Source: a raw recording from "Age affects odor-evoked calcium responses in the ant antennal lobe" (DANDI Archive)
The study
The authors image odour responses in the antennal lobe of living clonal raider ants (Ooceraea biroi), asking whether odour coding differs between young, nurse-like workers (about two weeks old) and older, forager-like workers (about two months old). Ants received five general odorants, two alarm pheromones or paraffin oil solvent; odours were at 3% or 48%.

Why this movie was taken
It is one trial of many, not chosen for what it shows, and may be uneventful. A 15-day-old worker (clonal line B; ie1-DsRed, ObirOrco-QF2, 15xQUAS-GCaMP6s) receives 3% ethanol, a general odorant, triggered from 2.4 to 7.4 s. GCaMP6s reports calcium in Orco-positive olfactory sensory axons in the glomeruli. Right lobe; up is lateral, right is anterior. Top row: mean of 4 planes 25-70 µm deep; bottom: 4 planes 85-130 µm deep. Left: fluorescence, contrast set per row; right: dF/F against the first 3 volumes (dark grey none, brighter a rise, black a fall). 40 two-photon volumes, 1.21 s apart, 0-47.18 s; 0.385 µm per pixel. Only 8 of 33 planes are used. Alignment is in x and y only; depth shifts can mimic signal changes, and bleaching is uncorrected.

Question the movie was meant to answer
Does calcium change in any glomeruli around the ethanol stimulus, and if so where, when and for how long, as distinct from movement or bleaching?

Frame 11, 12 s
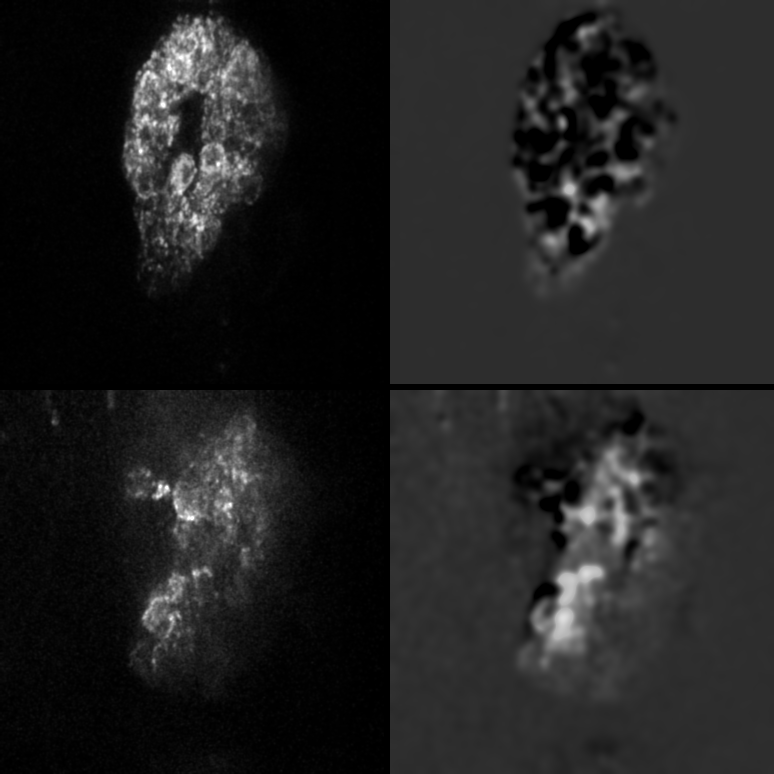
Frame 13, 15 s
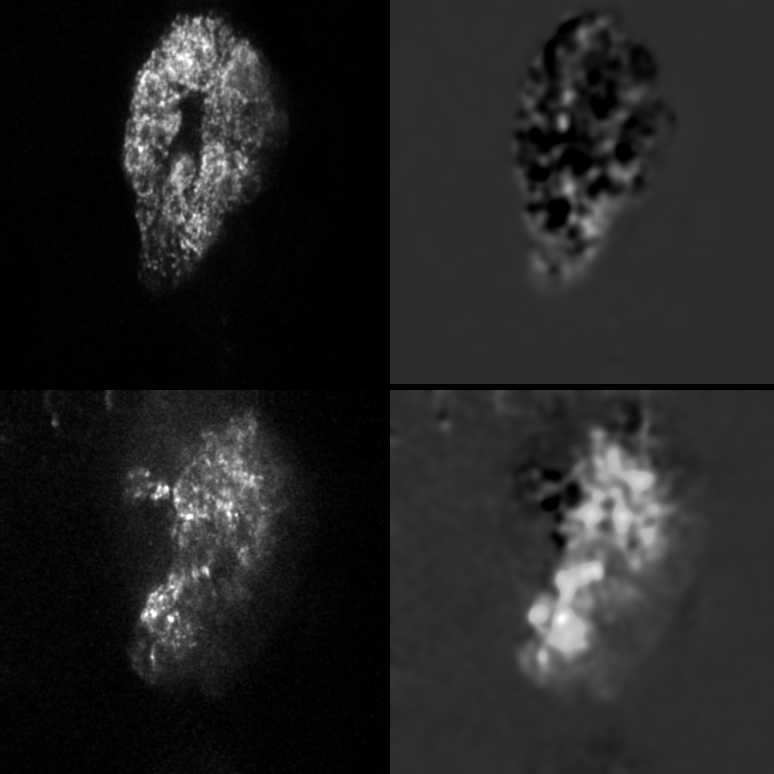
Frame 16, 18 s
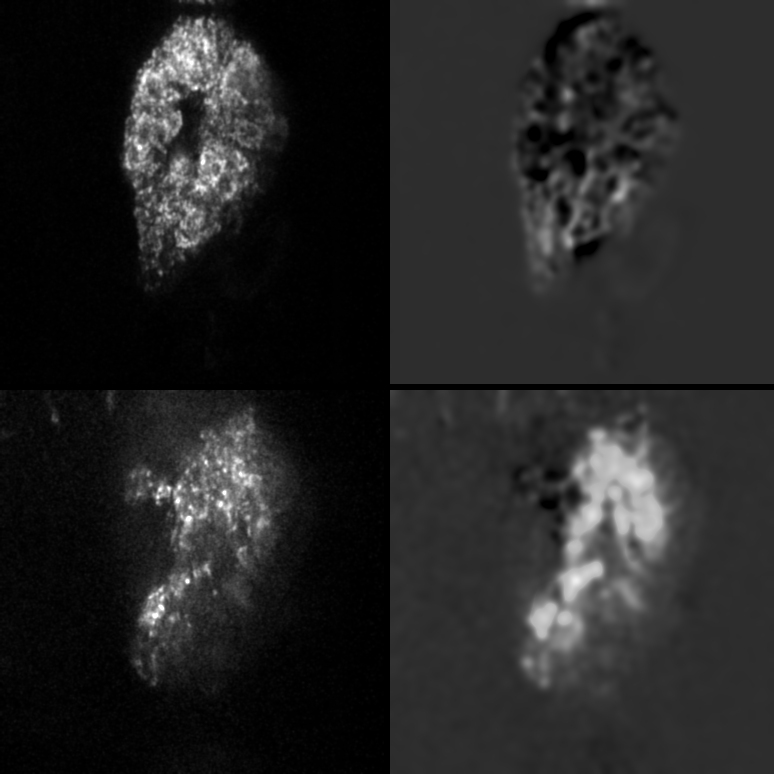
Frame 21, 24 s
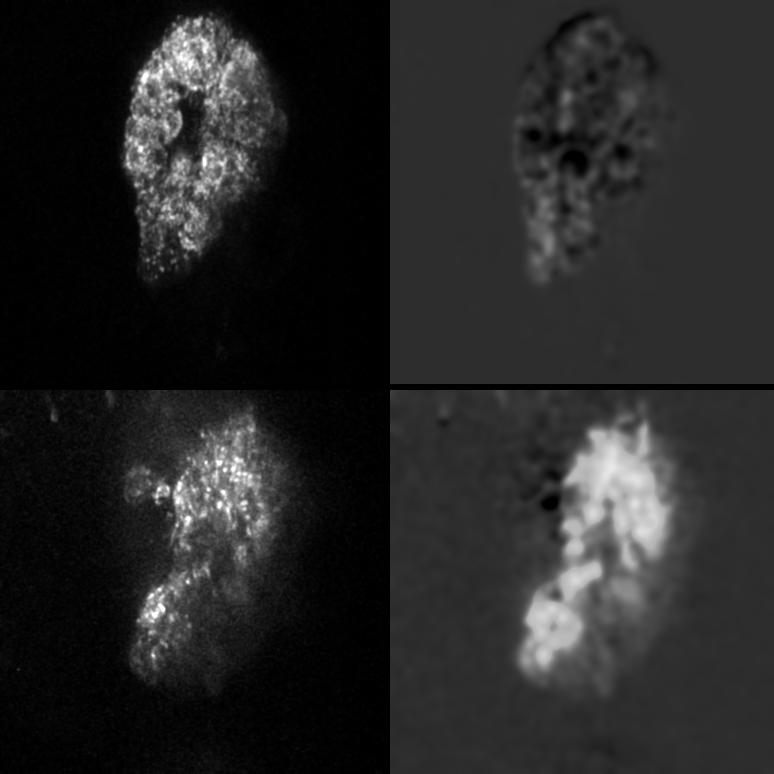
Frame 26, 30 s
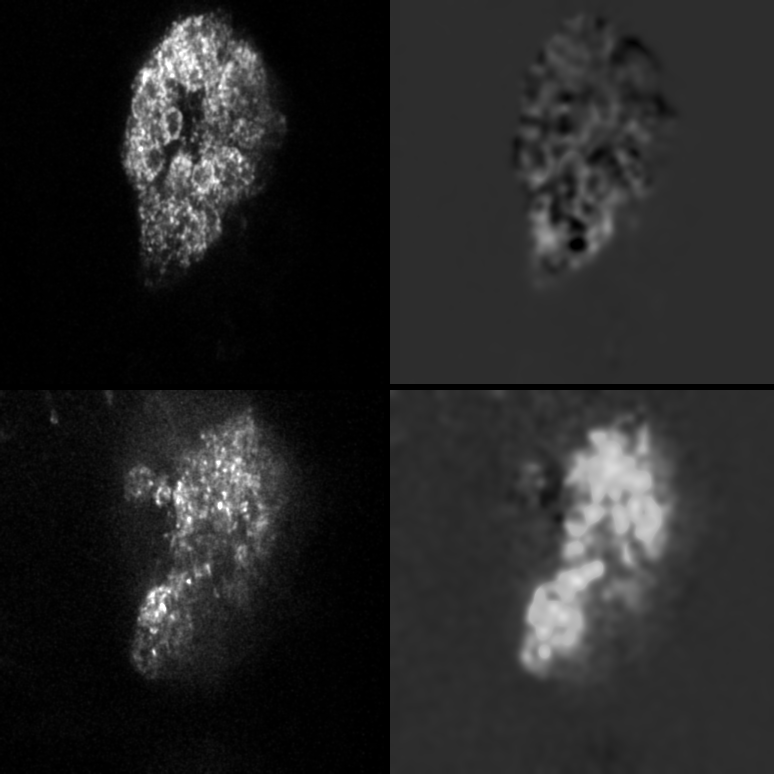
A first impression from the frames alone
Slow, regional rise in deep sensory terminals that starts after the odour window and lasts to the end of the trial. Seen: between 10 and 12 s the deep medial and anterior-lateral glomeruli brighten. By about 24 s they reach roughly 1.8 to 2 times rest, and at 47 s they are still about 1.4 times rest. The posterior terminals beside them return to their resting form and brightness. The rise grows while landmarks return toward the starting section, and it survives the jolts at 18, 30 and 44 s. Known: GCaMP6s decays within a few seconds after brief firing, so tens of seconds implies continuing calcium entry or slow clearance. Inference: sustained or modulatory calcium in a subset of Orco axons is likelier than a depth artefact, but local deformation remains possible. The late onset, and the absence of the rise in the ant's other trials as noted in the summary, argue against a reliable ethanol response.

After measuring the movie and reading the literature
Slow one-off calcium surge after a brain jolt
In one of six recordings opened, a large deep group of smell-nerve endings in an ant's brain slowly doubled in brightness from about 10 seconds, just after the brain jolted near the end of an odour puff, and stayed bright to the end; what caused it is unknown.

In one of six movies opened, a broad group of deep olfactory axon terminals brightened slowly, reached about twice rest by 22-24 s, and was still 1.46 times rest at 47 s. With the deep area defined at rest only, the figure is 1.55 at frames 17-24; the other five movies give 0.81-0.93. The first reader's observation holds.

What could not be tested comes first. There is no structural channel, three-dimensional alignment, or solvent trial here, and no other movie has a jolt as large: frame-to-frame similarity 0.10, against 0.63 at lowest elsewhere. The other trials' dimming during jolts is therefore a weak control.

Could averaging four planes, with depth motion uncorrected, have produced it? In part it distorts the start, because the rise begins while the section is displaced. It is unlikely to explain the whole. The region dimmed to 0.90 at greatest displacement and brightened as landmarks returned. Two posterior terminals came back into register at resting brightness. Mixtures of this ant's available sections reproduce control frames (R2 0.96-0.98) but not frames 20-24 without a gain of 1.88. Against this, antero-lateral texture matches rest at only 0.58-0.73, below its 0.89 ceiling; free gain still leaves R2 at 0.81; a dim control area also rose to 1.58; and tissue at 70-85 µm is not shown. I infer calcium, 88% likely.

The cause is untested. Onset was about 10-11 s, after the trigger, with no rise before the jolt. This ant's other ethanol and propionic acid trials show none, nor do three other ants. A small ethanol spot in another ant rose at about 4.8 s and also decayed over tens of seconds, and fly terminals can signal for 40-90 s after a 5 s odour. The reader's argument from duration is therefore weak: lateness, breadth and non-repetition need explaining, not length. A link to the unusually large jolt is the leading idea (about 40%), on a single coincidence; smaller jolts in three movies gave no new rise. An exceptional ethanol response and spontaneous activity remain open.

The paper does not report it. It describes broad activation by concentrated 3-hexanone and isopropanol, counted regions responding in at least two trials, and excluded some motion-affected trials. What is left as new is one late, slow, deep rise without a known trigger.

Deciding tests: align all 33 planes in three dimensions, use DsRed if it marks structure, and examine this ant's 21 odour trials and solvent trial in order for rises after movement without odour.

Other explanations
1. Depth or local deformation, about 12%. For: the rise follows a jolt; planes are aligned in x-y only; the jolt (frame-to-frame match 0.10) is far larger than any in the other movies (lowest 0.63), so their dimming is a weak control; texture match is incomplete. Against: neighbours in register do not rise; the region dims at greatest displacement; available sections cannot reproduce it.

2. Delayed or exceptional ethanol response, about 23%. For: it begins within 4 s of the trigger's end and lies within the paper's peak window, frames 9-14. Long signals are ordinary: another ant's small ethanol spot was 1.7x at frame 5 and 1.2x at frame 24, and fly ORN terminals signal for about 40-90 s after a 5 s odour. Against: that spot rose at about 4.8 s; this ant's other ethanol trial shows none (0 of 1); the paper does not call ethanol broad.

3. Movement-linked (antennal contact, self-released odour, strain or injury), about 40%. For: the largest jolt of all six movies comes 3-4 s earlier. Against: one coincidence; smaller jolts in this movie (frames 16-17, 26-28, 37) and in two other trials give no new rise. Alarm pheromone comes from the head, but reported responses to it are sparse.

4. Spontaneous or modulatory, about 25%. For: slow spontaneous OSN events in pupae of this species (abstract only). Against: adult; 0 of 5 other trials.

5. Bleaching, gain, saturation, splice: rejected, as neighbours are steady and frames distinct.

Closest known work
Nearest: PMC11265976 (opened), same ants, sensor and lobe; broad activation in young ants, but by 48% 3-hexanone or isopropanol. Left as new: a single late, slow, deep-only rise in a 3% ethanol trial after a jolt.

PMC3226658 (opened, passages): fly ORN terminals signal for about 40-90 s after a 5 s odour, with a delayed store-dependent component. Same: terminals, stimulus length, tens of seconds, so duration is not new. Differs: odour-evoked at each presentation, aequorin, fly.

PMC6581506 (opened, passages): fly ORN terminal calcium is sustained during long stimulation. Differs: stimulus continues.

PMC5960692 (opened, passages): post-stimulus patterns in fly ORN axons. Differs: reproducible, odour-specific.

PMC13733831 (opened, abstract only): slow, later synchronous spontaneous OSN events in developing O. biroi. Differs: pupae.

PMC12040470 (opened, passages): basiconic OSNs project to one glomerular cluster in ants; whether that is the rising group cannot be told.

PMC9941220 (opened, passages): O. biroi alarm pheromone comes from the head.

PMC8691435 (not opened, abstract seen): clean air pulses activate bee antennal lobe glomeruli.

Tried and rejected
- Travelling wave: half-rise times (11-17 s) vary by position but correlate with local dimming by the jolt (rho -0.60), so not claimed.
- Shallow tissue entering the deep slab: no texture match and shallow weight 0.07 or less in the mixture fit; 70-85 µm tissue is not shown.
- Response during the odour before the jolt: 0.99-1.03 at frames 3-5, 0.94 at frame 6, so none.
- Positive control: the area measure also finds the small ethanol spot in rec_16035187.
- "Comparable" jolts in the same ant: withdrawn. Lowest frame-to-frame match is 0.63 and 0.76 there against 0.10 here; lowest match to rest 0.54 and 0.38 against 0.08.
- Spreading depolarisation and stretch injury: searches returned nothing close.
- Trial order: only the main file's session id is visible.

